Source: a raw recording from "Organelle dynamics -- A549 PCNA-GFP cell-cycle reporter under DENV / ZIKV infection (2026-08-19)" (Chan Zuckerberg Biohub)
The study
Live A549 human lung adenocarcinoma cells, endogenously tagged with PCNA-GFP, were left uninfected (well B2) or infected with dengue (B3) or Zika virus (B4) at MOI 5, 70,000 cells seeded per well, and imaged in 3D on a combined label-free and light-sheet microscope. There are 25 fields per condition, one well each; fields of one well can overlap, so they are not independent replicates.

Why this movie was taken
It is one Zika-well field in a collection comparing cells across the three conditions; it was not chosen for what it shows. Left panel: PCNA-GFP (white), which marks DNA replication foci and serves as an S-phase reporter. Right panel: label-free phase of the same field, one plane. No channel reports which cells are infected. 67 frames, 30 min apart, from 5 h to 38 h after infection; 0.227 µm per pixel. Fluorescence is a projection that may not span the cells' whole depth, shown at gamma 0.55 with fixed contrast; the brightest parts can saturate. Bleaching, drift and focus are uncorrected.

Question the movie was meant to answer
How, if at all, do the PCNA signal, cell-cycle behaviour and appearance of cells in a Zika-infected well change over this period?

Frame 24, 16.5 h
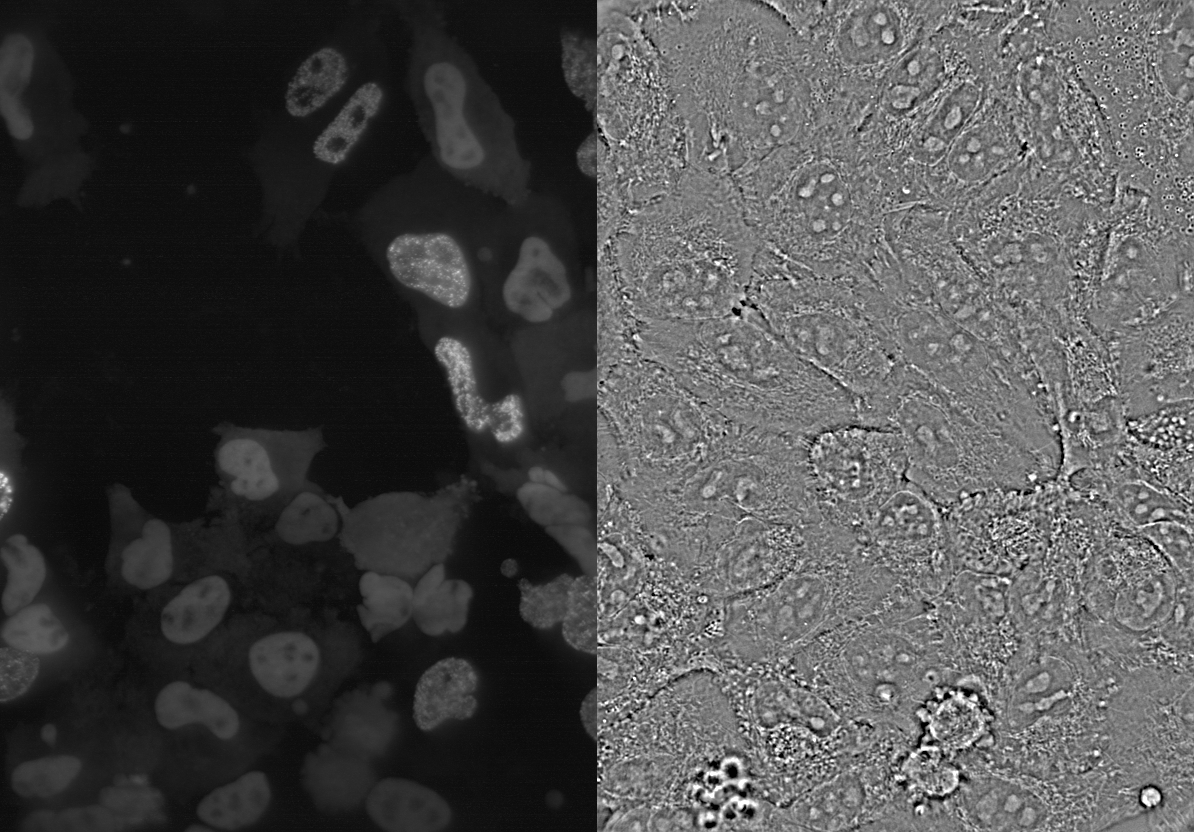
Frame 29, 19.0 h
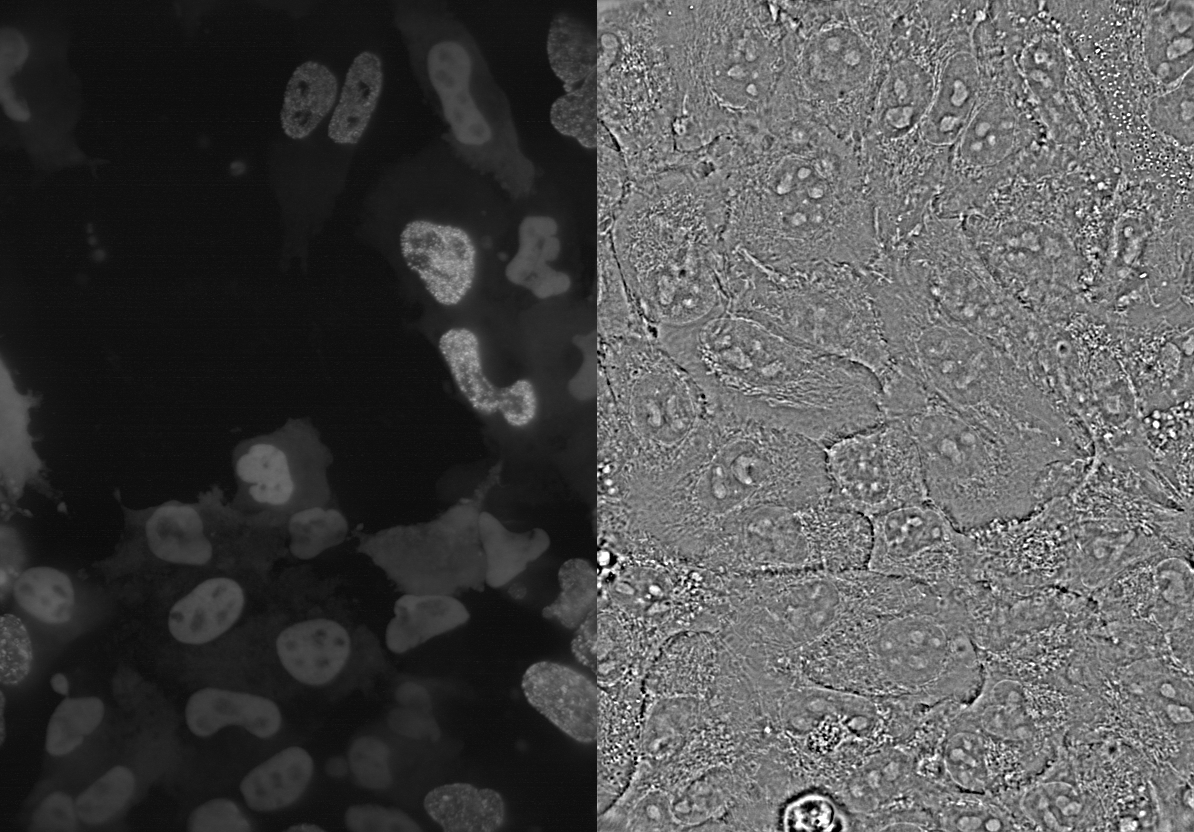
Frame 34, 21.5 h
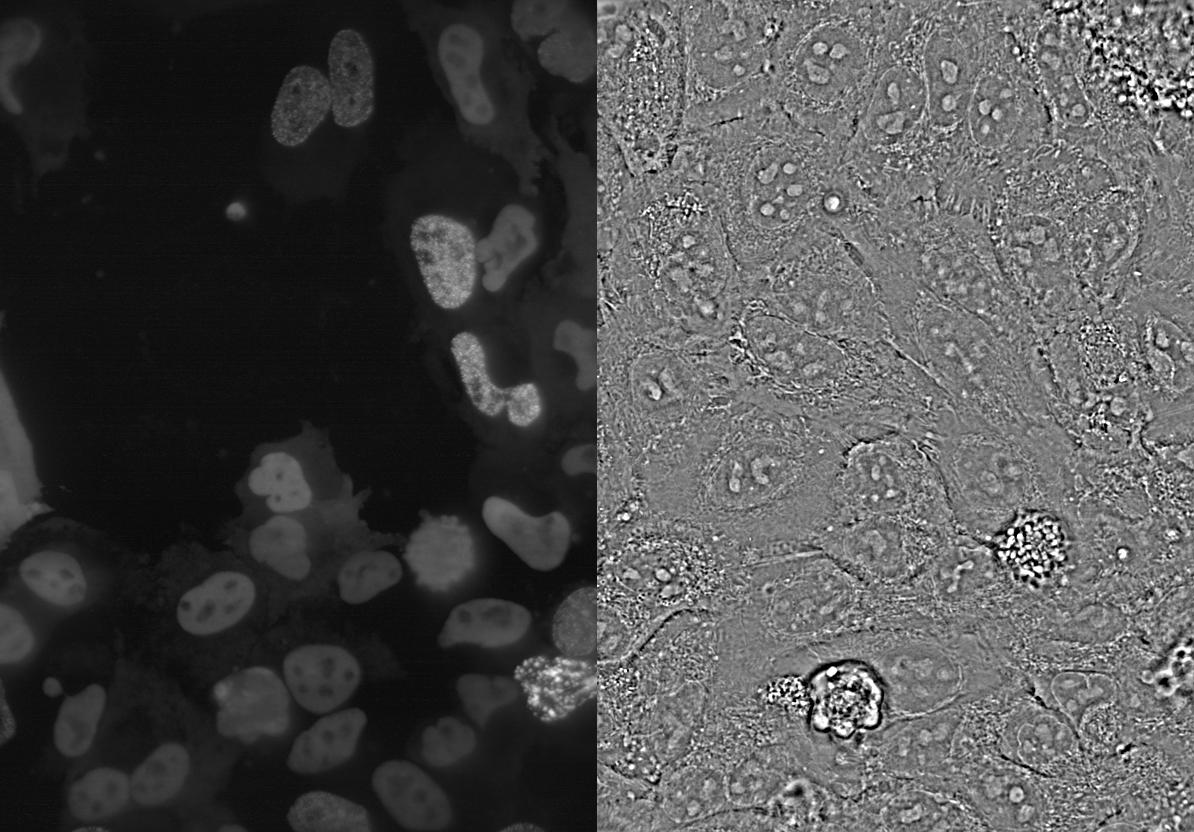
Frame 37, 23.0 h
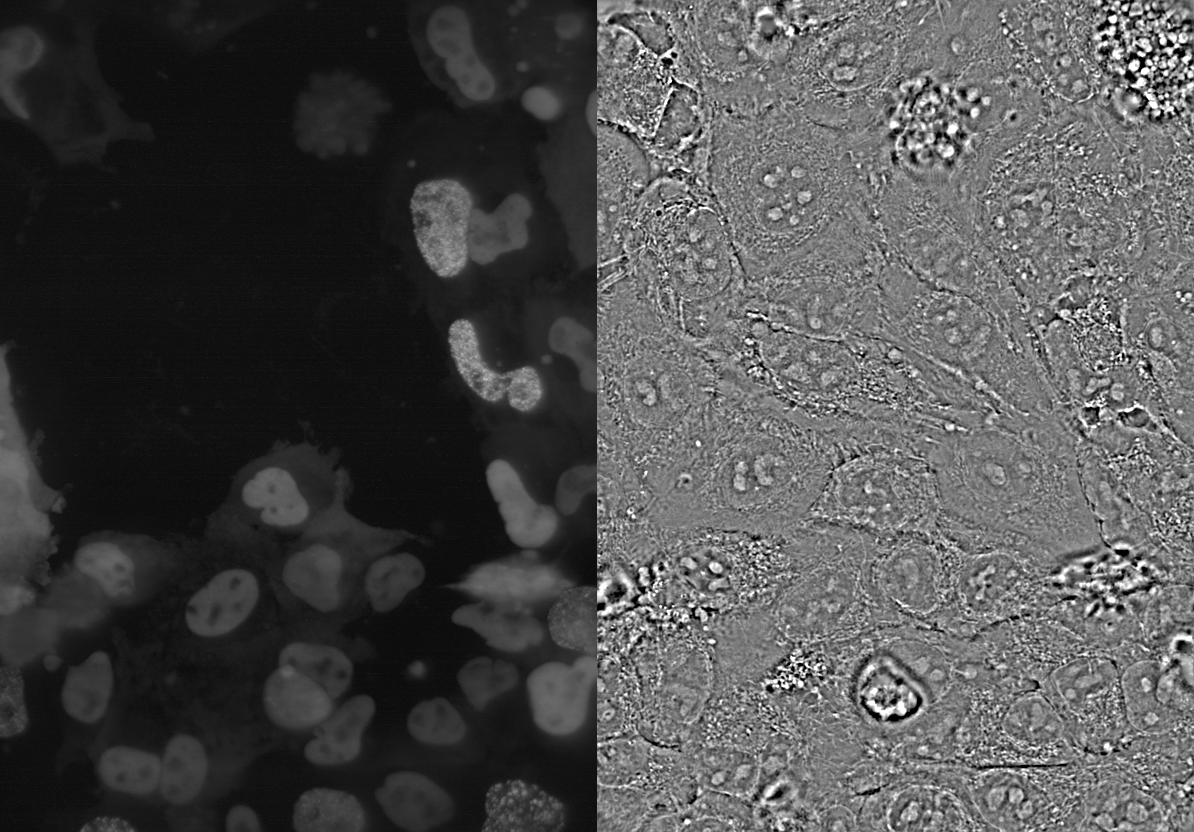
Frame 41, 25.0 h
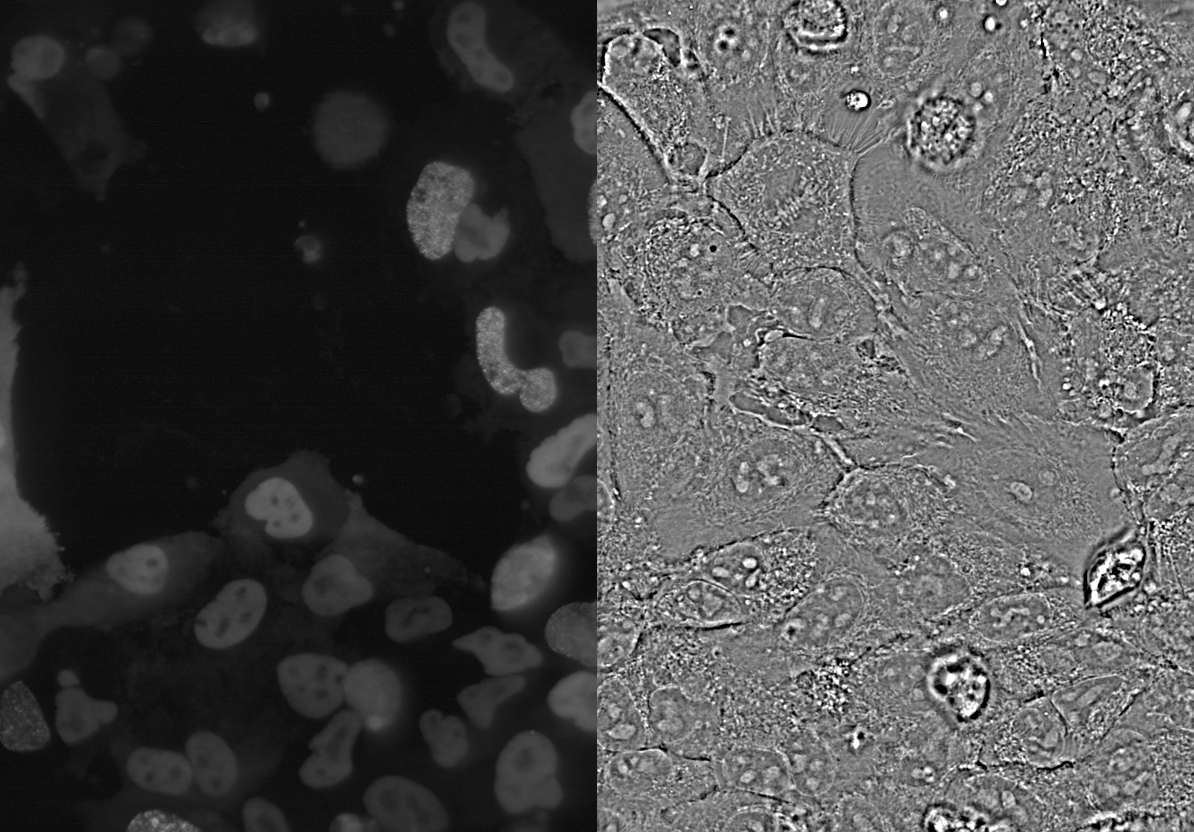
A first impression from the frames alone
Two sister cells enter S within an hour of each other, never finish it, and both die after unusually long PCNA focus retention. Seen: foci appear at 15.5 and 16.5 h and persist about 12 h and about 17 h, until each cell blebs at 28 and 34-34.5 h with no smooth G2 stage and no daughters. Earlier in the same field one followed nucleus had clear foci for only about 5 h. The longer-lived sister kept fine foci without the late coarse pattern. Inference: replication is stalled, slowed or repeated in a lineage-shared way, pointing to something inherited from the mother (damage, low nucleotide supply, or infection before division) rather than independent events. This is one lineage, so it could be chance.

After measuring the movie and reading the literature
Zika-well sisters die before finishing DNA copying
Two sister cells in a Zika-infected well began copying their DNA an hour apart and died 12 and 17 hours later without reaching the last stage, but one pair of uninfected sisters was just as synchronised and uninfected cells took as long to finish, so neither the length nor the shared timing is unusual.

No test here shows that these cells were infected, that their replication had stalled, or that their fates were linked. Those need viral staining, a nucleotide pulse and many sister pairs, none available.

PCNA gathers at sites of DNA copying, as many fine dots early and fewer, larger clumps late, before the nucleus turns smooth. The first reader reported two sisters that kept foci for 12 and 17 h and died, and proposed an inherited fault.

The events are real in 2 of 2 nuclei. The mother divides at 8.0 h; foci appear at 15.5 and 16.5 h and the nuclei fragment near 28.5 and 34.5 h. Neither reaches the coarse stage.

The comparison fails. The main-field comparator was already in S when filming began. Five uninfected nuclei, all from one field, spent 14.5 to at least 19.5 h in S. Two were sisters that entered one hour apart and took 15.0 and 14.5 h. Twelve hours is therefore unremarkable, 17 h is not outside the range, and close entry needs no inherited defect.

What remains is a flat course in one nucleus: its focus contrast stays low from about 5 h after onset to death, whereas one uninfected sister dips and then climbs. That nucleus also dimmed threefold. A projection that misses part of its depth, or local defocus, could flatten contrast, although its fine foci look sharp to the last frames.

Counting the neighbours weakens any general claim. In three Zika fields, 8 nuclei entered S after 10 h; 1 finished, 7 did not, but 5 of those ended or left view too soon to judge, leaving 1 finisher and 2 non-finishers, the reported sisters. Of 8 earlier entrants, 5 finished, four within 10-12.5 h, faster than the uninfected cells measured. The fifth, joined across a track break by position, seems to have taken about 21.5 h and still made coarse foci. A touching pair kept puncta for 28.5 h, though sparse and bright ones that may be late remnants. A nucleus in the main field entering view at frame 38 ended with high contrast near frame 56, and a right-hand one kept fine foci to the end, entry unseen. The evidence is mixed.

The best reading is death during an ordinary or somewhat slow S phase. A virus-driven stall is possible but rests on few cells, one well per condition and crowded fields. The nearest paper opened reports mitotic death in Zika-infected neural progenitors, a different outcome; A549 death under Zika is also published. The dataset has no paper.

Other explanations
(1) Genuine stall in S caused by infection, growing with time in the well; likelihood 0.2. For: the flat plateau of 1 nucleus; a touching pair in 0107 with foci from frame 10 and still punctate at frame 67, 28.5 h; another 0107 nucleus still fine at frame 38 after about 16 h. Against: a 0107 nucleus entered at 11.0 h and finished with coarse foci in about 11 h; the pair's foci become sparse and brighter, resembling late remnants; the two longest cases entered before 10 h, so the time-dependence is not supported.
(2) Inherited from the mother; 0.05. For: shared timing and fate. Against: 1 of 1 uninfected sister pair is equally synchronous and similar in S length; the Zika sisters die 6 h apart; n is one lineage.
(3) Projection depth, focus, bleaching or light dose; 0.15 for the plateau of the upper nucleus. For: its intensity falls about threefold, and both wells show a brightness step near frames 39-40. Against: its outline and fine foci stay sharp to frame 58, and the uninfected sister recovers contrast.
(4) Tracking error: rejected for these two nuclei.

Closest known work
Nearest opened: PMC9093132 (passages on S phase). Zika in human neural progenitors causes DNA damage and unscheduled mitosis with mitotic catastrophe. Same: Zika, disturbed cell cycle, death. Differs: neural progenitors, mitotic death; here A549 cells disappear in S without mitosis. What is left as new is two live-followed nuclei dying in S, with infection unknown.
PMC9606669 (opened, passages): Zika in A549 and RPE cells; loss of DNA-PKcs increases infected and dead cells. Same cell line and virus, death known; the passages seen give no S-phase timing.
Abstracts only: PMC5464964 (endogenous tagged PCNA as a cell-cycle reporter) and PMC3447815 (PCNA patterns separate early, mid and late S), the basis of the reading; PMC3887112 (parvovirus holds cells after S begins), a DNA virus.
From memory, not located: S-phase arrest by Zika in neural progenitors; a lead only.

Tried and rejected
Automatic tracks were usable for isolated nuclei but broke in crowded Zika fields and jumped from the upper sister to a neighbour after about frame 46; those values were dropped. A pooled Zika-versus-control duration test was abandoned because most late Zika runs are broken or censored. Area growth was dropped because the masks failed. Time-dependence of the stall was considered and withdrawn after counting: one nucleus entering at 11.0 h finished, and the longest cases entered earlier. Dengue could not be opened. Searches on sister-correlated S length gave nothing relevant. No tool calls remained for further tests at this revision.

